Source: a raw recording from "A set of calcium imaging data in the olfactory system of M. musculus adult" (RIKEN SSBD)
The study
Two-photon GCaMP imaging in living adult mice of olfactory sensory neurons (OSNs) and of mitral/tufted cell dendrites, under controlled nasal airflow and odor presentation. The collection varies airflow rate, odor, dilution, and periodic versus continuous airflow; each movie is one trial.

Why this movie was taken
It is one trial (field anterior1, trial 4) of the airflow-rate series, at rate 300 (probably mL/min); no odor is named. It films OSN axon terminals in olfactory bulb glomeruli. The GCaMP variant is not recorded. Both panels show the same 509 x 509 µm field, 1.99 µm per pixel. Left: fluorescence in gray, fixed contrast, lightly smoothed. Right: dF/F against the mean of 0-9 s, 4 µm blur; black no change, red +12%, yellow +32%, white +60% or more, blue -10%, cyan -20%. There are 104 frames, 0.429 s apart (3-frame running mean), from 0.0 to 44.2 s of a 45 s recording. Stimulus times are not recorded; onset near 13 s is inferred from sampled trials of the series. There is no motion or bleaching correction, sniffs are not resolved, fast flicker or banding may be aliasing, and strong signals can clip.

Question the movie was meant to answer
Does OSN terminal calcium change with nasal airflow at this rate, and if so when and in which glomeruli?

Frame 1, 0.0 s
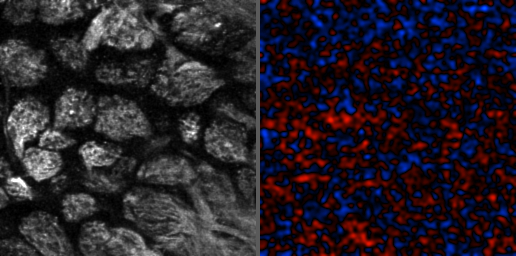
Axons of olfactory sensory neurons (OSNs) enter the olfactory bulb here and end in glomeruli, the roughly 40-150 µm islands of GCaMP-bearing neuropil. From other work, each glomerulus collects axons from OSNs expressing the same odorant receptor [PMC9240688], so each island reads out one receptor type. Streaked fascicles of incoming axons run among the glomeruli and fan over some of them, where the optical plane probably grazes the nerve layer. The dark gaps are unlabelled tissue, probably periglomerular cells, glia and vessels.

When an OSN fires, calcium enters its terminals and drives glutamate release onto mitral and tufted cell dendrites; GCaMP reports that presynaptic calcium. OSNs also fire spontaneously and respond to airflow, to degrees that differ with the receptor they express; airflow alone drove about half of glomeruli in earlier rodent work [PMC13116878]. This trial asks whether airflow at rate 300 raises terminal calcium, and whether only some receptor types respond.

For now the terminals appear to be at rest. The small rises and dips ignore glomerular borders and spill into the unlabelled gaps, and their faint banding fits noise or aliased breathing or pulse rather than activation of particular glomeruli. Some glomeruli are brighter than others, but resting brightness mixes GCaMP level, axon density, depth and baseline calcium, so it does not show which are active.

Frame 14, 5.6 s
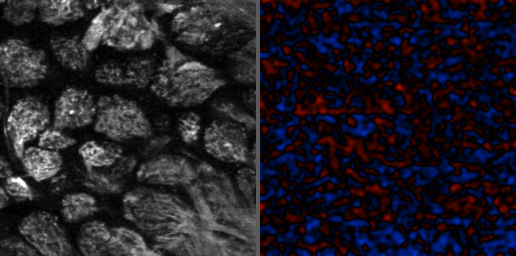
The OSN terminals stay at rest through these first 5.6 s: no glomerulus rises or falls as a unit. Terminals that fire together should brighten across their whole island and stop at its edge, since neighbouring glomeruli carry different receptors. Instead, the weak rises and dips reshuffle within about a second and cross glomeruli and unlabelled gaps alike. The thin straight streak now cutting across the mid-field glomeruli follows the scan lines, so it is more likely aliased breathing, pulse or slight motion than calcium entry.

This quiet does not mean the axons are silent. Because this interval is part of the dF/F reference, steady firing would be absorbed into the baseline, and calcium changes locked to single sniffs would be averaged out. What the movie does show is that no receptor population fires a slow, island-wide burst before the inferred airflow onset, which leaves a stable baseline for judging any later response.

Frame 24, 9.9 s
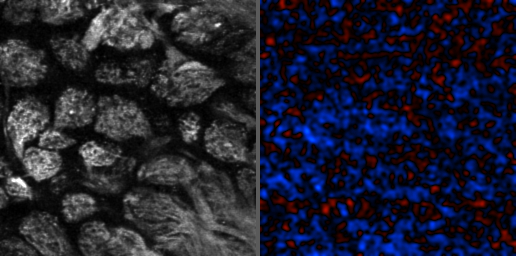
The OSN terminals remain at rest through 9.9 s, with no glomerulus gaining or losing calcium as a unit. The mid-field and lower-left glomeruli sit a few percent below their baseline mean in several of these frames, but so do the unlabelled gaps around them. A true fall in firing of one receptor population should stay within its own island, so a slight field-wide loss from bleaching, focus drift or blood-volume change is more likely, though a small shared drop in resting activity cannot be excluded. The strongest dip, a band near the lower-left glomeruli at about 8.6-9.0 s, crosses their edges along the scan direction. It loses its sharp outline by 9.9 s, although that area stays about 4% low as the shallow dip spreads around it. Its shape again suggests aliased pulse or breathing.

The current frame is the first described outside the 0-9 s reference, so its lack of island-shaped change is a fairer test of rest: no receptor population has departed from its earlier average before the inferred airflow onset.

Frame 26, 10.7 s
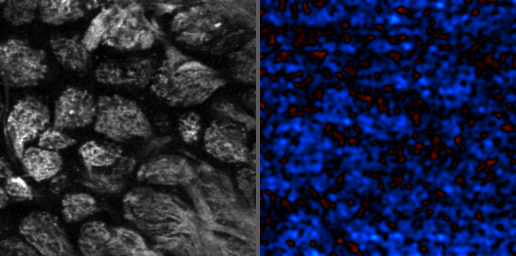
The OSN terminals still show no glomerulus-specific change, but the slight field-wide dip has spread: by 10.7 s most of the field, including the upper part that was mixed at 9.9 s, sits a few percent below its baseline mean. Glomeruli, incoming axon fascicles and unlabelled gaps share the dip, with no island standing out. Bleaching, which I suggested earlier, is too gradual to explain a spread within about 0.8 s by itself. A small shift in focus or a change in blood volume over the bulb, perhaps linked to breathing, fits better.

A shared fall in resting OSN firing, for instance during a pause between breaths, remains possible, because the gaps also collect some out-of-focus light from labelled axons and so are an imperfect control. Either way, no receptor population has gained calcium, and any airflow response will have to rise from this slightly lowered level.

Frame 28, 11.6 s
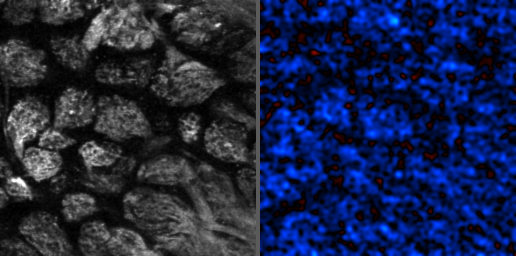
The OSN terminals still show no calcium rise in any glomerulus, and the slight fall below baseline deepens to its lowest point at about 11.6 s. Nearly every glomerulus shares it: most sit about 3-6% low, with the two adjacent mid-field islands at about 5-6% and the bright left-edge one at about 7%. No receptor population stands clearly apart from this spread.

The gap just below the mid-field pair looks closer to baseline, but that is weak evidence of a loss confined to glomeruli, because uncorrected detector offset makes up much of the gap's signal and hides a proportional fall there. So uniform a change across many receptor types fits a focus or blood-volume change, perhaps linked to breathing, better than reduced firing in particular OSNs. A small shared drop in resting firing remains possible. No airflow-driven excitation is visible yet.

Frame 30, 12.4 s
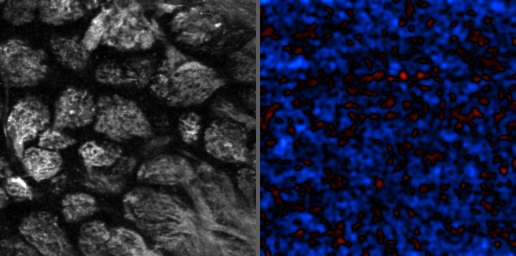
The OSN terminals drift back toward their baseline calcium level, still without a glomerulus-specific rise. The shallow field-wide dip weakens between 11.6 and 12.4 s, from about 3.4% to 2.3% across the field, in incoming axon fascicles as well as in glomeruli. The two adjacent mid-field glomeruli recover in step with the rest, to about 2-3% below baseline. Bleaching does not reverse this quickly, so it cannot be the main cause of the dip. A brief focus or blood-volume change, or a small transient drop in resting firing shared by many receptor populations, remains possible.

The strongest rise is a thin band along the scan direction, building from 12.0 s. It crosses parts of two upper mid-field glomeruli and the gap between them without filling either. Terminals sharing one receptor should brighten across their island, so this is more likely aliased pulse or breathing, or slight motion, than the start of an airflow response.

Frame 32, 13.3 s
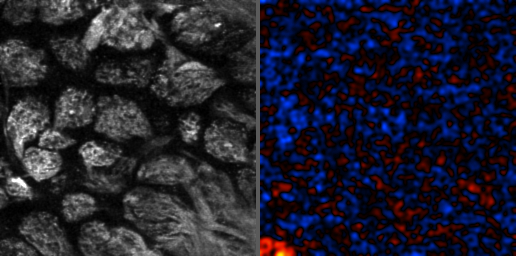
The first OSN terminals now gain calcium: a dim glomerulus cut off by the lower-left corner of the field, at rest at 12.9 s, has risen by 13.3 s to roughly 5-20% above baseline. Unlike the earlier scan-line bands, this rise is compact, much stronger than the flicker and largely confined to one patch, as expected when OSNs sharing a receptor fire together. Its timing fits the inferred airflow onset, so airflow probably drives it, through pressure-sensitive OSNs or trace odor in the air stream. The running mean blurs the onset by about one frame. If each frame is scanned from the top, this bottom-edge island is also read a few tenths of a second later than the top of the field, which would flatter its lead.

A weaker rise of about 4% over the axon fascicles at lower right may be early recruitment but remains tentative. The small, bright glomerulus at the left edge stays within its flicker. Most other glomeruli, including the two mid-field ones I followed, stay near rest, so any response starts unevenly across receptor populations.

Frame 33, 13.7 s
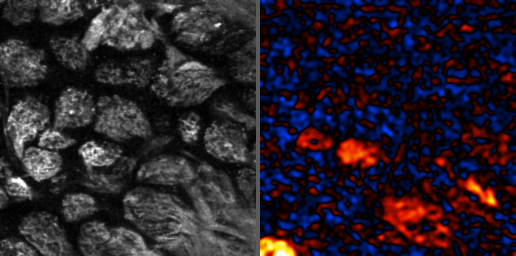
Airflow, if it began near 13 s as inferred, is now recruiting several OSN populations but sparing most. By 13.7 s calcium has risen in three more glomeruli: the small bright mid-left one (about 6-20%), the smaller one to its left (about 6%), and the large streaked one at lower centre (about 8%). Each rise largely follows its own island, as expected when axons sharing a receptor fire together. The corner glomerulus, which led, climbs to about 17-55%. Its head start may mean more sensitive OSNs or earlier stimulation, although the running mean blurs the order and scan timing within a frame could supply part of a lead this short.

The rise at lower right sharpens into a narrow strip along the fascicles, at about 20%, probably calcium in active incoming axons or the edge of a responding glomerulus.

The two mid-field glomeruli I followed stay at or slightly below baseline beside the responders. This argues against a field-wide focus or blood-volume change, but pressure and trace odor remain indistinguishable.

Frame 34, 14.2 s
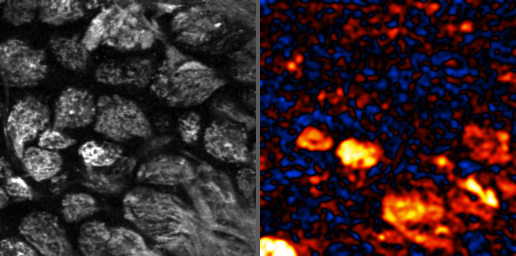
The responding OSN populations keep firing, and terminal calcium builds up within the same islands instead of spreading into their neighbours. By 14.2 s the small bright mid-left glomerulus has risen to about 20-50% above baseline, its smaller left neighbour to about 18%, and the large streaked one to about 20%. The corner glomerulus reaches the 60% display limit over part of its area, and its unclipped fluorescence is still climbing. The climb probably reflects calcium entry outpacing clearance, plus slow GCaMP kinetics and the running mean.

Airflow also appears to recruit another receptor population: the round glomerulus near the right edge, patchy at 13.7 s, now rises across most of its island, by about 8% on average. Its later start, beside islands read at nearly the same moment in each scan, suggests less sensitive OSNs or later stimulation. The fascicle strip reaches about 40-60%, with a weaker rise on its lower-left side, so it may be active axons feeding a partly sectioned glomerulus.

The two mid-field glomeruli still show no island-wide rise.

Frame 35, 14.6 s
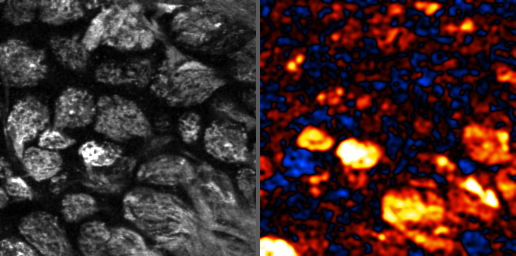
The active OSN populations keep driving calcium into their terminals, now at graded levels set receptor population by receptor population. By 14.6 s the small bright mid-left glomerulus clips above 60% over part of its island, its smaller left neighbour and the large streaked one reach about 30%, and the late round one near the right edge doubles to about 16%. The fascicle strip also clips in places, and a partial island at the right edge just below the round glomerulus now joins at about 15%. The corner glomerulus, the first to respond, has almost stopped climbing in its unclipped fluorescence, so calcium entry and clearance are already near balance there. In the later islands entry and slow GCaMP binding still outpace clearance.

Small spots inside otherwise quiet glomeruli, including two in the upper field, persist and strengthen, so they are probably active axon bundles rather than flicker.

The glomerulus just below the small left responder dips by about 5-10% across much of its island. Reduced OSN firing or presynaptic inhibition from active neighbours could do this, but one weak dip could also be a focus change.

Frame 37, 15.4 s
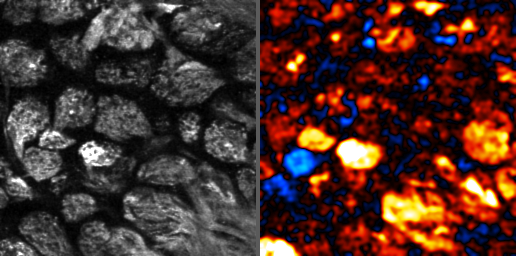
Airflow, if it began near 13 s, now appears to push terminal calcium both ways: some OSN populations stay excited while at least one falls below rest. The glomerulus just below the small left responder deepens steadily from about 6% to 14% below baseline and fills its island, so the focus change I offered for its first weak dip is less likely, though not excluded. Its OSNs probably fired tonically at rest and are now suppressed, or their terminals are under GABA-B or dopamine D2 presynaptic inhibition, known in this circuit [PMC7304284]. The small bright left-edge glomerulus also dips, by about 7%. The falls start roughly a second after the rises, which fits the slower decay of calcium and of GCaMP, a later inhibitory step, or both.

Excitation levels off in most responders, including the round glomerulus near the right edge at about 22%, as calcium entry and clearance near balance. The partial island below it still creeps upward from about 20%.

The large lobed upper glomerulus rises in part, bordered by sharp dips that appear alongside the left-hand suppression. The tissue there shows no sideways shift beyond a few tenths of a micrometre, so small active and suppressed axon bundles are plausible, although a slight change in depth remains possible.

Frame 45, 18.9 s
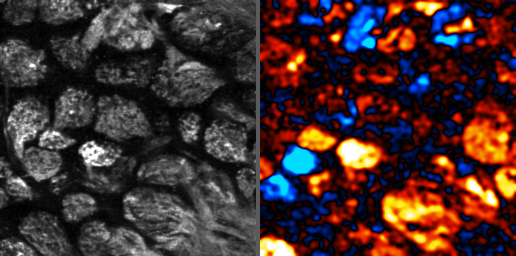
Airflow, if it is still on, now holds excited OSN populations near a plateau while suppression deepens and spreads to others. The glomerulus below the small left responder falls to the display limit of 20% below baseline over most of its interior by 16.7 s, and its unclipped fluorescence shows it still falling at 18.9 s. The bright left-edge glomerulus follows more slowly, reaching about 15-20% below by 18.9 s. The elongated left lobe of the upper glomerulus falls as a unit, from near baseline at 15.4 s to about 8% below by 16.7 s and 13% by 18.9 s, so it is probably a separate suppressed glomerulus.

Such sustained, island-shaped falls suggest substantial resting calcium, probably from tonic firing. Moving air might clear ambient odor or otherwise reduce receptor drive. Presynaptic inhibition is possible. GABA-B control of OSN terminals is thought to act largely within a glomerulus [PMC7335155], but short axon cells also contact OSN terminals across several glomeruli [PMC12443305].

Most responders ease slightly, the small left one from about 33% to 27% and the large streaked one from 34% to 29%, consistent with continued input and mild adaptation. The right-edge partial island alone keeps climbing, to about 28%.

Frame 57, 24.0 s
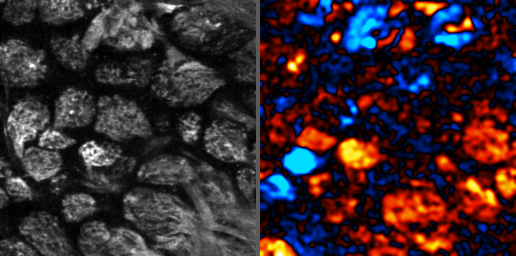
Airflow drive probably ends or weakens just before 24.0 s, because the excited OSN populations lose calcium together. From 18.9 to 23.2 s most nearly hold their plateau, while the small bright mid-left glomerulus eases from about 47% to 35%, consistent with mild adaptation. Then, in under a second, the large streaked glomerulus falls from about 24% to 14% above baseline and the round right-edge one from about 18% to 12%, and the corner glomerulus and fascicle strip drop below the display limit. Such synchrony across receptor types suggests a shared loss of input, with terminals clearing calcium and GCaMP slowly releasing it, rather than separate adaptation. Non-responders change by only a few percent, so a focus shift cannot explain most of it.

Suppression reached its depth at about 20-21 s, by the unclipped fluorescence of the deepest glomerulus, and has barely lifted. The two suppressed left glomeruli and the elongated upper lobe all remain low, so their resting drive may return more slowly.

The paired rises and dips in the upper field also persist. They are not explained by measurable sideways movement, so axon bundles that stay active or suppressed, or a small change in depth, remain possible.

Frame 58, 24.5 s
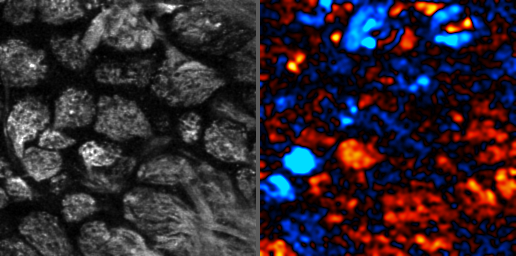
The excited OSN populations keep losing terminal calcium, which supports airflow ending or weakening just before 24.0 s, because excitation has not rebounded in any of them. The small left responder falls to about 6%. The large streaked and round right-edge glomeruli drop to about 6-8% above baseline and turn patchy, as expected when a fading signal approaches the noise. The small bright mid-left glomerulus falls to about 16%.

Clearance looks uneven: the fascicle strip still holds about 20% and the partial island at the right edge about 16%. The strip started higher, so it could simply be partway through a similar decay. The partial island also started above its round neighbour, but it retains more than half of its rise where the neighbour keeps only about a third, so some of its OSNs may still be firing, or its terminals may clear calcium more slowly.

The suppressed left glomeruli show no clear recovery yet, even in the unclipped fluorescence of the deeper one. Their reduced drive or inhibition therefore seems to outlast the excitation.

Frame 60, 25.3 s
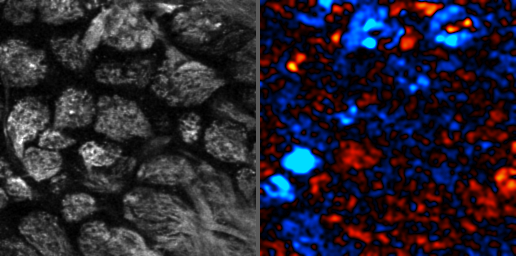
The excited OSN terminals have cleared most of their extra calcium, as expected if airflow drive stopped just before 24.0 s and firing has not resumed. By 25.3 s the large streaked and round right-edge glomeruli are a mix of small rises and dips near baseline. The small bright mid-left glomerulus falls by more than half in 0.8 s, to about 6%, and the corner glomerulus fades similarly. The fascicle strip also drops, to about 7%, which supports a higher starting level rather than slower clearance. The partial island at the right edge still holds about 10%, with brighter patches near 20%, so residual firing or slow clearance remains plausible there.

Suppression is only starting to lift. The elongated left lobe of the upper glomerulus eases from about 16% to 12% below baseline as a unit, as resting drive or released inhibition would produce. The left-edge glomerulus holds at about 15% below. The deepest suppressed glomerulus is still at the display limit, but its unclipped fluorescence has begun a slow climb, so recovery there has started without being visible in the fractional change.

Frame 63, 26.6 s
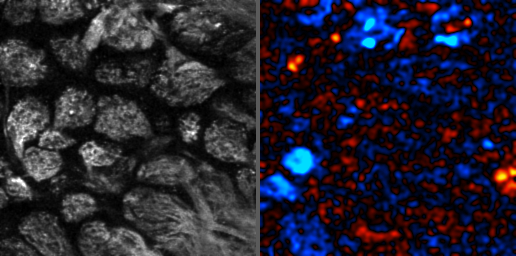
The OSN terminals are nearly back to rest after excitation, and suppression is now plainly lifting. The small bright mid-left glomerulus loses its remaining rise by about 26.2-26.6 s, and the fascicle strip fades into the flicker, completing a decay expected once input stops and calcium is cleared. The deepest suppressed glomerulus comes off the 20% display limit over more than half of its area, the left-edge one eases to about 12% below baseline, and the elongated upper lobe to about 6%. Resting drive is probably returning in all three, or inhibition waning, more slowly than excitation decayed.

The partial island at the right edge instead breaks into spots that stay at, or rise slightly above, their earlier level. Slow clearance, which I offered, now fits poorly; continued firing in some axons or a small change in depth fits better.

The elongated lower-left glomerulus stays about 5% low across much of its area, perhaps weak suppression or focus drift. In the upper field the small raised spots lose about half of their excess, while the dark ones hold. That split resembles fast-decaying excitation beside slow recovery from suppression.

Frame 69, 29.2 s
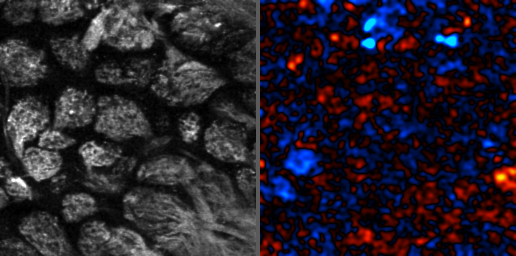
The suppressed OSN terminals keep regaining calcium, gradually and without rebounding above rest. Between 26.6 and 29.2 s the deepest glomerulus climbs steadily from the display limit to about 10% below baseline, and the left-edge one eases to about 6% below. The elongated lobe of the upper glomerulus is the first to recover, reaching baseline by about 27.9 s apart from small dark spots. The deep island recovers across its whole area, as expected when axons sharing a receptor regain drive together.

This recovery lags the excited terminals, which were near rest by about 26.6 s. GCaMP normally reports rising calcium faster than falling calcium, so the indicator alone is unlikely to set this pace. Because the three islands recover at different rates, the pace seems to belong to each receptor population. Tonic OSN firing may be resuming slowly, perhaps as ambient odor returns or receptors recover sensitivity; lingering presynaptic inhibition is also possible.

The weak lower-left deficit fades into flicker, while the right-edge partial island stays raised in spots, so continued firing there remains unresolved.

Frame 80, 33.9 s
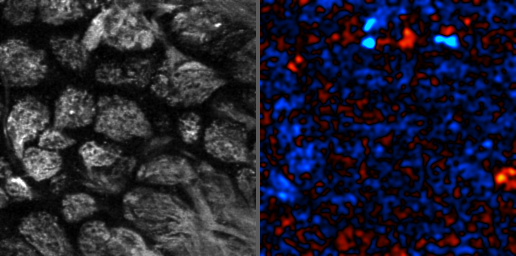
The suppressed OSN terminals are now recovering very slowly. The deepest glomerulus goes from about 9-10% below baseline at 29.2 s to a patchy 6% by 33.9 s, while the left-edge one stays about 4-7% low. Their resting drive has probably returned only partly. By 33.0-33.9 s, however, a shallow dip of about 2% also covers other glomeruli, so bleaching, focus or blood volume may now account for some of the remaining deficit.

The two adjacent mid-field glomeruli rise weakly, most clearly at 31.8 s (about 2-5% on average, with brighter patches), then lose the rise by 33.0 s. It stays mostly within their islands, so brief firing, perhaps linked to breathing, is possible. It is barely above the flicker, and a focus change would also show most in bright neuropil, so I do not count it as a response.

The earlier excited populations stay near rest, with no second burst. Only the right-edge partial island stays raised, at about 7% with a spot near 20%. Sideways tissue movement there is too small to explain it well, so lingering activity in some axons or a small change in depth remains open.

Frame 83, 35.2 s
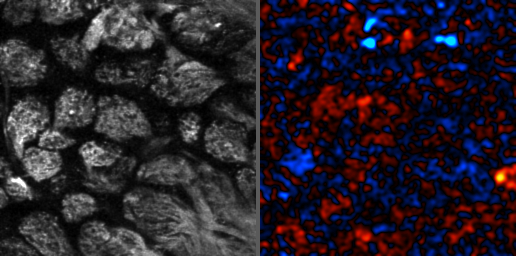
The most deeply suppressed OSN population still has not regained its resting drive, and its deficit now stands out more clearly. The shallow dip across the other glomeruli lifts between 33.9 and 35.2 s, yet this island stays about 6-7% below baseline across most of its area. Bleaching, focus or blood volume, which I suggested might explain part of what remained, therefore fit poorly here unless they act on this island alone. Lasting low OSN firing or slow recovery of receptor drive is more likely. The left-edge glomerulus instead returns close to baseline, apart from a small low spot, although the field-wide lift probably contributes.

The two adjacent mid-field glomeruli rise again, by about 2-5%, mainly in their upper parts and partly bridging the gap between them. Recurrence after the 31.8 s rise makes slow spontaneous or breathing-linked activity somewhat more plausible, but weak patches also rise elsewhere, so a focus or blood-volume change remains possible. The airflow-excited populations show no clear second burst.

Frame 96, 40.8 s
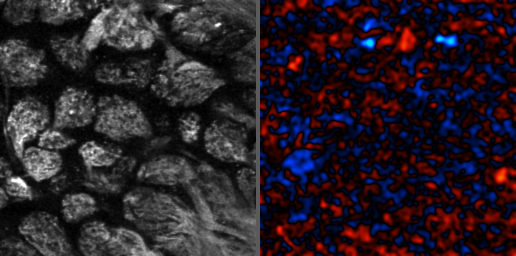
The most deeply suppressed OSN population holds its lowered calcium level, with no measurable recovery between 35.2 and 40.8 s. Its terminals stay about 5-7% below baseline across the island, while neighbouring glomeruli and gaps fluctuate around zero, so recovery has stalled rather than merely slowed. That leaves a persistent drop in resting firing, perhaps through receptor or cAMP-pathway adaptation or continued loss of ambient drive. GCaMP unbinding or clearance is far too fast to last about 17 s after the inferred airflow end, though local bleaching or a small lasting focus shift at this island cannot be ruled out.

The two mid-field glomeruli lose most of their rise by 36.0 s and do not repeat it at that strength, so the case for slow spontaneous activity weakens. The airflow-excited populations remain near rest.

The right-edge partial island fades to about 15% in its brightest part, and one of the persistent dark spots in the upper field loses about two fifths of its depth. Both changes are gradual, as slowly waning activity and slowly returning resting drive would be; a slow shift in depth could look alike.

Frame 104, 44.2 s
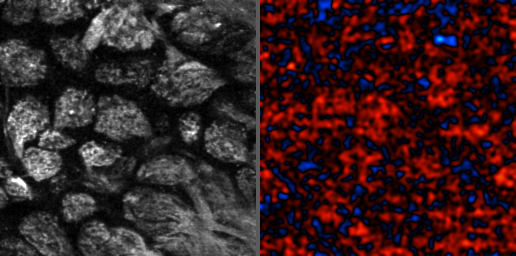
The most deeply suppressed OSN population returns close to its baseline calcium level, but as the whole field lifts. Its island-wide deficit breaks up from about 42 s and leaves only a small low spot by 44.2 s, while other glomeruli rise about 2-6% above baseline. Measured against those neighbours it is still several percent low, so most of this apparent recovery is shared. A focus or blood-volume change, or a shared rise in resting firing, probably carries the island upward while its own drive still lags.

The two adjacent mid-field glomeruli reach about 5-6% at 44.2 s. Several other glomeruli reach 4-5% at the same time, so this rise is part of the field-wide lift and does not point to activity of their own.

The dark spots in the upper field ease further, in step with the slow return of suppressed terminals, although a slow change in depth is not excluded. The airflow-excited populations show no second burst. Across this trial, then, a subset of receptor populations was excited from about 13.3 s and at least three were suppressed from about 14.6 s onward, with slower recovery from suppression; without recorded stimulus times, airflow remains the probable cause.

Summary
OSN axons carrying the same receptor converge on a glomerulus, where firing admits calcium into their terminals and drives glutamate release onto mitral and tufted cells. Until about 12.9 s the terminals stayed near rest, apart from a weak field-wide dip that was deepest at about 11.6 s. From 13.3 s calcium rose first in the corner glomerulus, then by 13.7-14.2 s in the small bright mid-left, small left, large streaked and round right-edge glomeruli. About a second after the rises, at 14.6-15.4 s, two left glomeruli began to fall, and the elongated lobe of the upper glomerulus followed by 16.7 s. The deepest passed 20% below baseline and kept falling until about 20-21 s. Excitation largely held until about 23 s, with mild decline in some islands. It then dropped in several islands together just before 24.0 s and was nearly gone by 26.6 s, except in spots at the right edge, as expected if a shared drive ended. The suppressed terminals regained calcium more slowly, and the deepest deficit was still about 5-7% at 40.8 s. By 44.2 s it was near baseline, but mainly through a field-wide lift.

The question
Yes, probably. Terminal calcium clearly changed from about 13 to 24 s, in a subset of glomeruli. The 12.4 s frame shows rest. The 15.4 s frame shows strong rises in the corner, small bright mid-left, small left, large streaked and round right-edge glomeruli, with falls in two left glomeruli; many others changed weakly or not at all. The 26.6 s frame shows excitation nearly gone and suppression persisting. A second trial of this field, at rate 200, excited and suppressed the same main glomeruli at nearly the same times, which makes spontaneous activity an unlikely cause and airflow the probable one. No stimulus times are recorded, and trace odor or altered breathing could contribute. Changes were smaller at rate 200, as rate dependence would predict, but one trial at each rate cannot establish it. The small spots in the upper field recurred there too, and sideways movement does not explain them, though a repeatable shift in depth might.

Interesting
1. Two neighbouring glomeruli, and an elongated island in the upper field, lost calcium while others gained it. OSNs fire spontaneously and are driven by airflow and, to a small extent, ambient odor [PMC13116878], so moving air may have removed a tonic drive, or terminals may have been inhibited presynaptically. I am confident of the two left falls, which also appear at rate 200, less so of the upper one, which was much weaker there, and unsure of the cause. Repeat trials with filtered air, with and without GABA-B and D2 blockers, would help separate these.

2. Suppression both began and ended later than excitation. Excited islands lost half of their rise at about 24.0-24.7 s, whereas the three suppressed ones recovered halfway only at about 26-29 s. This suggests slow return of receptor drive or lingering inhibition. I am confident of the lag through about 29 s, and the two left glomeruli also recovered late at rate 200. I am less sure that the small deficit after 31 s is biological: at rate 200 the deep island returned to baseline. Motion-corrected trials with varied airflow durations, alongside imaging of OSN cell bodies, could show whether the lag begins in the nose.

3. Excitation began at slightly different times. The corner glomerulus led by about 0.3 s, and again led, by less, at rate 200. Part of that lead may come from its place at the end of each scan. The round right-edge one was late here but not at rate 200. This could reflect sensitivity or the OSNs' position in the nasal cavity. My confidence is low, because the running mean blurs onsets. Faster imaging with recorded onset and breathing, across several airflow rates, would test whether the order repeats.

